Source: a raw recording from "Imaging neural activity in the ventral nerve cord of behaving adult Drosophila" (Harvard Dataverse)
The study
The authors open the dorsal thorax of adult female flies and use two-photon microscopy to record nerve cord neurons while the tethered fly moves its legs on an air-supported ball.

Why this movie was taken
It is one whole trial of many, collected to learn when MANs, which project from the nerve cord to the brain, are active during spontaneous behaviour. Earlier work had only activated them artificially. Left: x-z cross-section of the neck connective (vertical is depth, scale unknown; 0.104 µm/px horizontally). Cyan is GCaMP6s (calcium), red is tdTomato (activity-independent), white is both. A dorsal and a ventral pair are labelled, but spots are not individually identified, other axons may appear, and the fly's left/right is unrecorded. Shifts or changes shared by both colours suggest tissue motion, which is not corrected. Right: simultaneous infrared side view; yellow is a computed tint on pixels that moved. 300 frames, 0.821 s apart (0-245.4 s), each the mean of 2 scans with one camera snapshot, so steps and walking direction are not resolved. No air puff was detected; there is no control group.

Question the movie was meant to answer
Does calcium in the labelled axons change over the trial, and is any change related to what the fly is doing?

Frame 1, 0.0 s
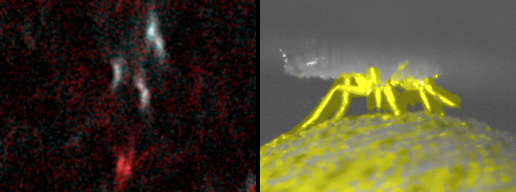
Moonwalker ascending neurons carry signals from the leg-controlling circuits of the ventral nerve cord up to the brain, and their axons are seen here in cross-section as they pass through the neck connective. When such a neuron fires, its voltage-gated calcium channels open, calcium enters the axon, and GCaMP6s brightens, then fades over a second or more. tdTomato ignores calcium, so it marks where the axon is. A rise in GCaMP6s without a matching rise in tdTomato would suggest activity, whereas a joint change would suggest tissue movement. Earlier artificial activation linked these neurons to backward walking; this trial asks when they are active on their own.

At the start the fly is already active: its legs and the ball surface both register movement, as expected if it is walking or pushing the ball, though direction and gait cannot be read. Three profiles carry both proteins, with GCaMP6s relatively strongest in the one at the far end of the depth axis. The other two lie side by side and may be one axon caught twice, because each frame averages two scans and the connective can move between them. A further profile at the opposite end shows tdTomato but little GCaMP6s, so it is probably low in calcium or poor in sensor. The two ends may correspond to the dorsal and ventral pairs. One frame gives no baseline, so unequal sensor expression could explain these differences as well as unequal firing.

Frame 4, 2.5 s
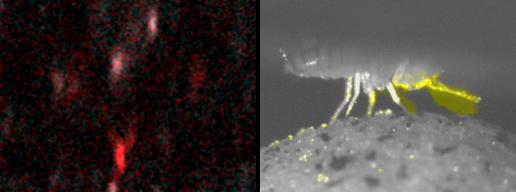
The fly stops driving the ball and switches behaviour. Ball movement falls to almost nothing between 0.8 and 2.5 s, most legs stay planted, and by 2.5 s the legs at one end of the body, probably the forelegs, are held off the ball and sweeping, perhaps in grooming.

Over the same interval, the profiles that carried strong GCaMP6s lose about half of it relative to tdTomato, which remains clear in them. The fall is already under way at 0.8 s, while the ball still moves, so firing had probably slackened before the fly stopped, with calcium then being pumped out and the slow sensor unbinding. The tdTomato-dominated profile keeps little GCaMP6s throughout.

The connective also moves. At 0.8 s each strong profile appears as two copies, and by 1.6 s each is single again, so the apparent extra axons were probably the same ones displaced between the two averaged scans. A faint profile to one side gains tdTomato as the fly stops, probably because the shift in posture brings it into the plane. Identities are therefore uncertain, which also weakens my matching of the two depth ends to the dorsal and ventral pairs.

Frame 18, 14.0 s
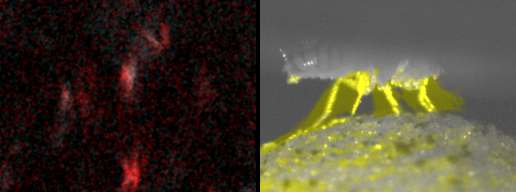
The fly grooms for several seconds, pauses, then drives the ball again. Until about 9.8 s the forelegs and head move together while the other legs stay planted and the ball is still, which strengthens the grooming reading. By 12.3 s the forelegs have come down and the fly is nearly motionless, but its abdomen changes shape: its surface slides backward and, at 13.1-14.0 s, the underside near the tip pushes downward. By 14.0 s all visible legs and the ball move.

During grooming, GCaMP6s keeps falling relative to tdTomato in the two profiles opposite the tdTomato-dominated one, levelling off near a fifth of it by about 8 s. The decline is slow, with a time constant of roughly 3 s, which would fit clearance from the axons without strong new firing. Vigorous foreleg movement alone therefore does not visibly raise calcium in them, nor does the abdominal movement at 13.1 s. Within the frame in which the ball starts to move, GCaMP6s about doubles in both, hinting that these MANs begin to fire as whole-body locomotion starts. The tdTomato-dominated profile stays at its low level; its transient splitting probably reflects tissue motion during scanning.

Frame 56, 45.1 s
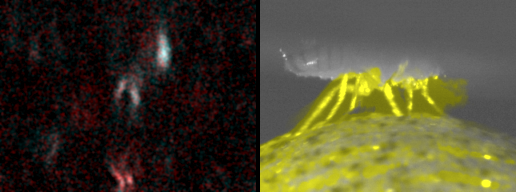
The fly keeps its legs and the ball moving, and two MAN profiles now show a large, sustained calcium rise. GCaMP6s climbs within about two seconds of the ball starting to move and by 18.1 s reaches several times its 14.0 s level, without a comparable gain in tdTomato, so tissue shift alone is a poor explanation. It stays high relative to tdTomato through 44 s, much longer than the sensor's decay, which suggests repeated firing. This strengthens the link with locomotion, although cause and direction of walking remain unknown.

The coupling is not simply graded: GCaMP6s is already high at 18.9 s, when the ball moves less than later, and at 45.1 s it has begun to fall in both axons while the ball still moves. They are probably firing less.

The tdTomato-dominated profile also responds, but weakly. Its GCaMP6s, about a tenth of its tdTomato while the fly groomed, rises to about half by 20-22 s and again near 37 s. This signal lies on the profile itself, so it is not a general brightening. All three profiles repeatedly appear doubled, probably because the connective moved between the two averaged scans rather than because new axons appeared.

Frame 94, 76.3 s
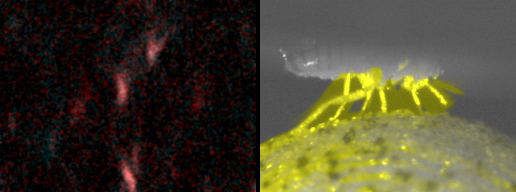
Two MAN profiles keep up strong calcium signalling for most of this interval, with a lull at each end while the fly is still moving its legs. The fall that had begun by 45.1 s deepens in both axons to a minimum at 46.8-47.6 s, then reverses within one frame. Both stay elevated, with fluctuations, through 72 s. From 73 s GCaMP6s falls steadily, and by 76.3 s it is well below tdTomato, which still marks both axons, so firing probably fell and calcium was cleared.

The legs and ball register movement at every moment of the second decline, so no pause explains it. Leg movement alone therefore does not set MAN activity, and my link to locomotion needs narrowing: these axons may report a particular walking state or direction. Posture offers a clue. In both lulls the surface of the abdomen slides slightly backward and down, as if the fly had changed its stance or effort.

The tdTomato-dominated profile behaves differently from the other two. Its weak GCaMP6s triples relative to tdTomato between 71.4 and 75.5 s, just as theirs collapses, so it cannot simply be picking up their stray light and may carry a separate signal.

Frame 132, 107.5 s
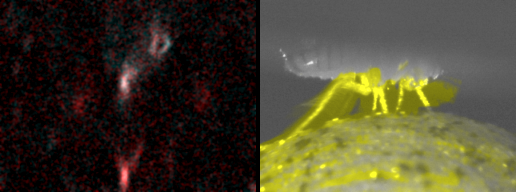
The two responsive MAN axons return to strong calcium signalling, then fluctuate together at a lower level. Their lull bottoms out at 77.2 s; GCaMP6s then climbs back above tdTomato by about 80 s and stays high to about 89 s. It falls again to a second minimum at 94.4 s, rebounds at 96.9 s, is low at 100-102.6 s, and at 103.4-107.5 s recovers only partly, about equally in both. Their shared timing suggests common input, perhaps as a pair, with calcium clearing whenever firing slackens.

The fly's legs and the ball register movement throughout, yet calcium differs widely. The ball moves least at 78.8 s, when calcium is recovering, and its markings smear most at 96.9 s, suggesting fastest rotation, when calcium is short of its peak. MAN activity therefore does not simply track ball speed; walking direction or state remains possible but unresolved.

The tdTomato-dominated profile reaches one of its strongest GCaMP6s levels at 105.1 s, about six tenths of its tdTomato, while the other two are only moderate, so it responds on its own schedule. From about 88 s a diffuse GCaMP6s haze without tdTomato also appears beside the responsive pair and fades over some 15-20 s, probably from other tissue or axons entering the plane.

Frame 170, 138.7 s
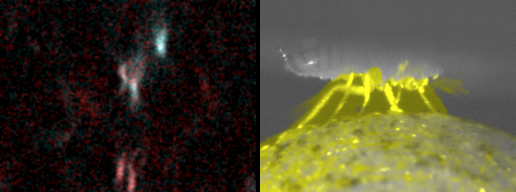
The two responsive MAN axons switch between low and high calcium while the fly keeps moving its legs and the ball. From 109 to 114 s GCaMP6s is nearly gone from both although tdTomato remains, so firing had probably slackened and calcium had been cleared almost to its grooming level. It then rebounds about fivefold within 1.6 s, peaks near 117 s, and sinks to about two thirds of tdTomato by 123.1 s. Two further peaks, near 127 and 131 s, are followed by another dip at 134.6-135.5 s and a return by 137-138.7 s. The lower level I described at 107.5 s was therefore not lasting.

The axons rise and fall together, which still fits shared input. The one at the depth extreme usually shows somewhat more GCaMP6s relative to tdTomato, which could reflect sensor expression or position in the plane rather than unequal firing.

The ball keeps moving throughout the five-second lull, further weakening a simple link to movement. The abdomen's surface again sits slightly back and down during it and shifts forward as calcium returns. The tdTomato-dominated profile also falls close to its resting GCaMP6s level in this lull and regains about four tenths of its tdTomato by 116.6 s, so here it follows the others.

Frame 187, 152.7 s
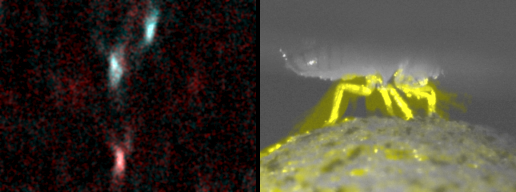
The two responsive MAN axons go through another coordinated lull and recovery. GCaMP6s is high in both at 141.2 s, falls by 143.6 s and is outweighed by tdTomato at 144.5-146.1 s. It returns strongly by 147.0 s, dips to an intermediate level at 149-150 s and is high again at 151-152.7 s. Recovery within one frame suggests renewed firing, with calcium entering faster than it had been cleared. At 141.2 s the middle axon responds strongly too, so its weaker signal at 138.7 s was not a fixed limit.

The ball moves slightly less during the 146.1 s lull and more as calcium returns, which would fit a locomotor link. However, calcium was already falling at 143.6 s, when ball movement was extensive, and is high at 152.7 s, when the ball moves little. Lingering calcium could explain the latter.

At 150.2 s both axons are doubled, and the corresponding copies differ in GCaMP6s. If these are successive scans, calcium may have changed between them. The tdTomato-dominated profile follows the same course at a weaker level: its GCaMP6s is about half its tdTomato at 141.2 s, half that in the lull, and back to about half by 152.7 s.

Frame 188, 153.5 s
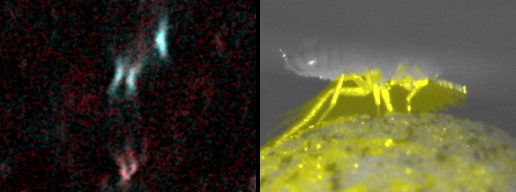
The two responsive MAN axons keep their calcium high as the fly goes from limited to vigorous movement. GCaMP6s still exceeds tdTomato in both, most strongly in the axon at the depth extreme, while movement spreads across much more of the ball. A hindleg stretches far back and what is probably a foreleg reaches forward off the ball, as in a wide stride or a push.

Continued firing would explain the maintained signal, but over 0.8 s slow calcium clearance and sensor unbinding could also contribute. Calcium was already high before this surge, so the surge did not trigger it; the axons could have begun firing earlier in the bout, or reflect locomotor state rather than vigour.

The middle axon now appears as two copies and the tdTomato-dominated profile also spreads, probably because the connective moved between scans. Both middle copies carry similar GCaMP6s, unlike at 150.2 s, suggesting steadier calcium. The tdTomato-dominated profile is near its own maximum, with GCaMP6s about six tenths of its tdTomato, so its weak response is high at the same time.

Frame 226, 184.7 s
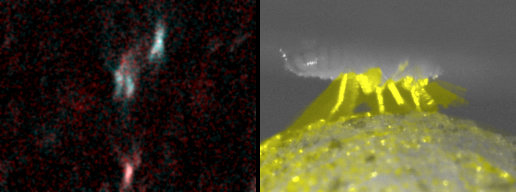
The two responsive MAN axons fall into a deep lull, then fire strongly again while the fly keeps moving its legs and the ball. After a brief dip at 157.6 s GCaMP6s is high again at 159-160 s, then declines smoothly, falling below tdTomato in both axons by 162.6 s and reaching a fifth of it by 171-173 s. That is as low as when the fly groomed with the ball still. The fall has a time constant near 3 s and no rebounds, so few strong bursts can have occurred for about ten seconds. GCaMP6s starts back in both axons at 174.0 s and dominates by 174.8 s.

The ball and legs move extensively all through the decline, so this is the clearest case of locomotion without a MAN signal. The ball slows briefly at 174.0 s, just as calcium returns, as if the fly were changing what it does rather than starting to move. The abdomen's surface slides back and down during the lull and jumps forward with the recovery, which would fit a change of walking state or effort.

At 174.0 s all profiles shift together, indicating tissue motion. The tdTomato-dominated profile loses its weak GCaMP6s in the lull and regains it between 175.7 and 184.7 s, slightly after the others, so it too responds.

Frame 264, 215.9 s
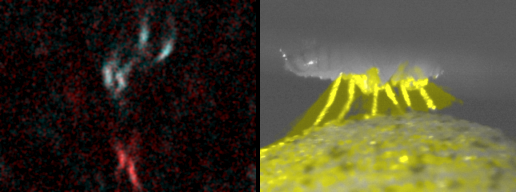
The two responsive MAN axons keep alternating between strong calcium signalling and brief lulls. GCaMP6s falls to about half of tdTomato at 188.0 s, rebounds by 189.7 s and stays mostly high until 197 s. It sinks again to a minimum at 202.8 s, is high from 204 to 208 s, falls below tdTomato at 210-211 s and is high again from 212.6 to 215.9 s. Bouts of firing separated by calcium clearance would explain this, and the shared timing still favours common input.

The ball and legs move in all three lulls. The ball moves extensively at both 205.2 and 210.9 s, and its briefest slowing, at 211.8 s, comes as calcium is already returning, so its movement again fails to predict calcium. A probable foreleg is raised off the ball in some lulls but also at 195.3 s with high calcium, and single snapshots of a stepping leg cannot separate posture from ordinary steps.

At 215.9 s all three main profiles are doubled, indicating tissue motion. The tdTomato-dominated one shows its strongest GCaMP6s of this interval, a little over half its tdTomato, at 208-209 s, when the others are already falling. It is weak at 215 s when they are strong, so its timing only partly matches theirs.

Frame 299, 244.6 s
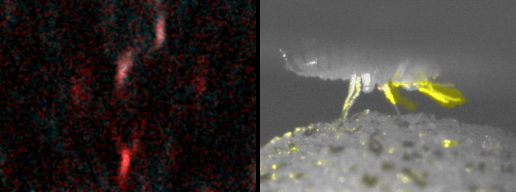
The fly ends its walking bout and the two responsive MAN axons lose their calcium signal, echoing the transition at 2.5 s. By 244.6 s the ball is almost still and the rear legs are planted, while what are probably the forelegs sweep off the ball, perhaps grooming. GCaMP6s has fallen below tdTomato in both axons, so firing has probably dropped and calcium been cleared. Calcium fell first: GCaMP6s drops by nearly half between 239.7 and 242.2 s while the ball still moves, and the ball all but stops only at 243.0 s. This could be a signal that precedes stopping, or one more lull that the halt happened to follow.

Before this the axons cycle every several seconds, with peaks at 220.8, 228.2, 233-235 and 239 s and lulls at 226.6, 231.5 and 237.3 s, all during extensive ball movement. A foreleg is raised at 229.8 s with high calcium but not clearly at 225.7 s with low calcium, so foreleg posture does not explain the lulls. Overall, strong calcium signals accompany locomotion but not all of it, and foreleg movement alone is not enough. Walking direction remains untested. The tdTomato-dominated profile keeps a weak, varying GCaMP6s signal, highest just before the halt and falling after it.

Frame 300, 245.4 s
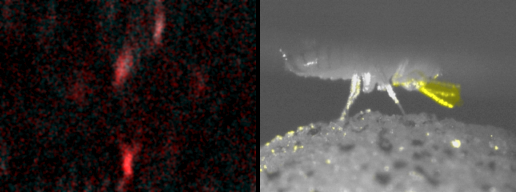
The fly settles into foreleg movement while both responsive MAN axons stay low in calcium. The probable forelegs keep sweeping off the ball, with slight movement at the head, which fits grooming. The leg behind them, probably a middle leg, was still moving at 244.6 s but is now planted, and the ball has almost stopped. GCaMP6s weakens a little further relative to tdTomato in the middle axon, and only a modest amount remains in the axon at the depth extreme. This would fit continued calcium clearance and sensor unbinding without strong renewed firing, although so small a change over 0.8 s could be noise.

The trial thus ends much as it was by 2.5 s, with foreleg movement, a nearly still ball and low calcium. This supports the view that foreleg movement alone does not strongly drive these axons. The lulls during walking still show that locomotion is not sufficient, and one trial cannot identify the walking state or direction that matters.

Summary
Moonwalker ascending neurons carry nerve cord signals through the neck to the brain. Firing lets calcium into their axons and brightens GCaMP6s, while tdTomato marks the axon regardless. At 0 s the fly moved its legs and the ball, and two axons, one probably imaged twice, carried both proteins. By 2.5 s the ball had nearly stopped, the probable forelegs were sweeping, as in grooming, and GCaMP6s was falling, reaching a low plateau by about 8 s. It rose in both axons as the ball moved again at 14.0 s and was strong by 18.1 s without a matching tdTomato rise. Apart from a dip at 47 s it stayed mostly high until 72 s, then alternated between strong signals and lulls (including 77, 94, 109-114, 146, 164-173, 188, 203, 211 and 227 s) in both axons together, while the legs kept moving. Bouts of firing separated by calcium clearance would explain this. Calcium fell again from 240 s; the ball nearly stopped at 243 s, foreleg sweeping resumed and calcium stayed low to 245.4 s. A tdTomato-dominated profile gave a weaker signal, about a tenth of its tdTomato in grooming but a third on average in locomotion.

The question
Partly. Calcium very probably changes in two axons, and weakly in a third profile: GCaMP6s swings severalfold while tdTomato still marks them, so tissue displacement alone is a poor explanation. Signals were low during foreleg movement with a still ball and strong only during bouts of leg and ball movement, suggesting a link with locomotion. In two recordings of other flies in the same dataset, the signal was likewise higher on average when the ball moved. The link is incomplete: calcium sank to its grooming level during extensive ball movement at 164-173 s. Only two transitions into quiet and one return to walking were seen. Uncorrected motion, slow sensor decay, unresolved walking direction and a single trial prevent identifying the relevant behaviour or showing cause.

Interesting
1. Calcium collapses during continued walking, then recovers, sometimes within a second or two (114.1-115.8 s). In lulls the abdomen's surface tends to sit slightly back and down, and its position follows calcium far better than ball movement does, although it does not predict the low calcium of grooming. The axons may report a walking state: in other recordings MANs encoded ball pushing and backward walking more prominently than forward walking (PMC10076225). The lulls are fairly certain, their meaning is not. Faster imaging with measured ball rotation and abdominal posture could test this.

2. Two axons rise and fall together almost throughout, suggesting shared input, perhaps to a pair. I am fairly confident of the shared timing, less of the cause, because motion and shared background could add correlation. Motion-corrected GCaMP6s/tdTomato ratios, axon tracing and paired recordings would help.

3. The tdTomato-dominated profile responds weakly and partly on its own schedule: it rose at 75 s as the others collapsed and was high at 105 s when they were moderate. If it belongs to the other pair, dorsal and ventral MANs may carry different information. Confidence is low: it may have little GCaMP6s, or not be a MAN. Tracing it, staining for the sensor and activating it directly would separate a weak response from scarce sensor.

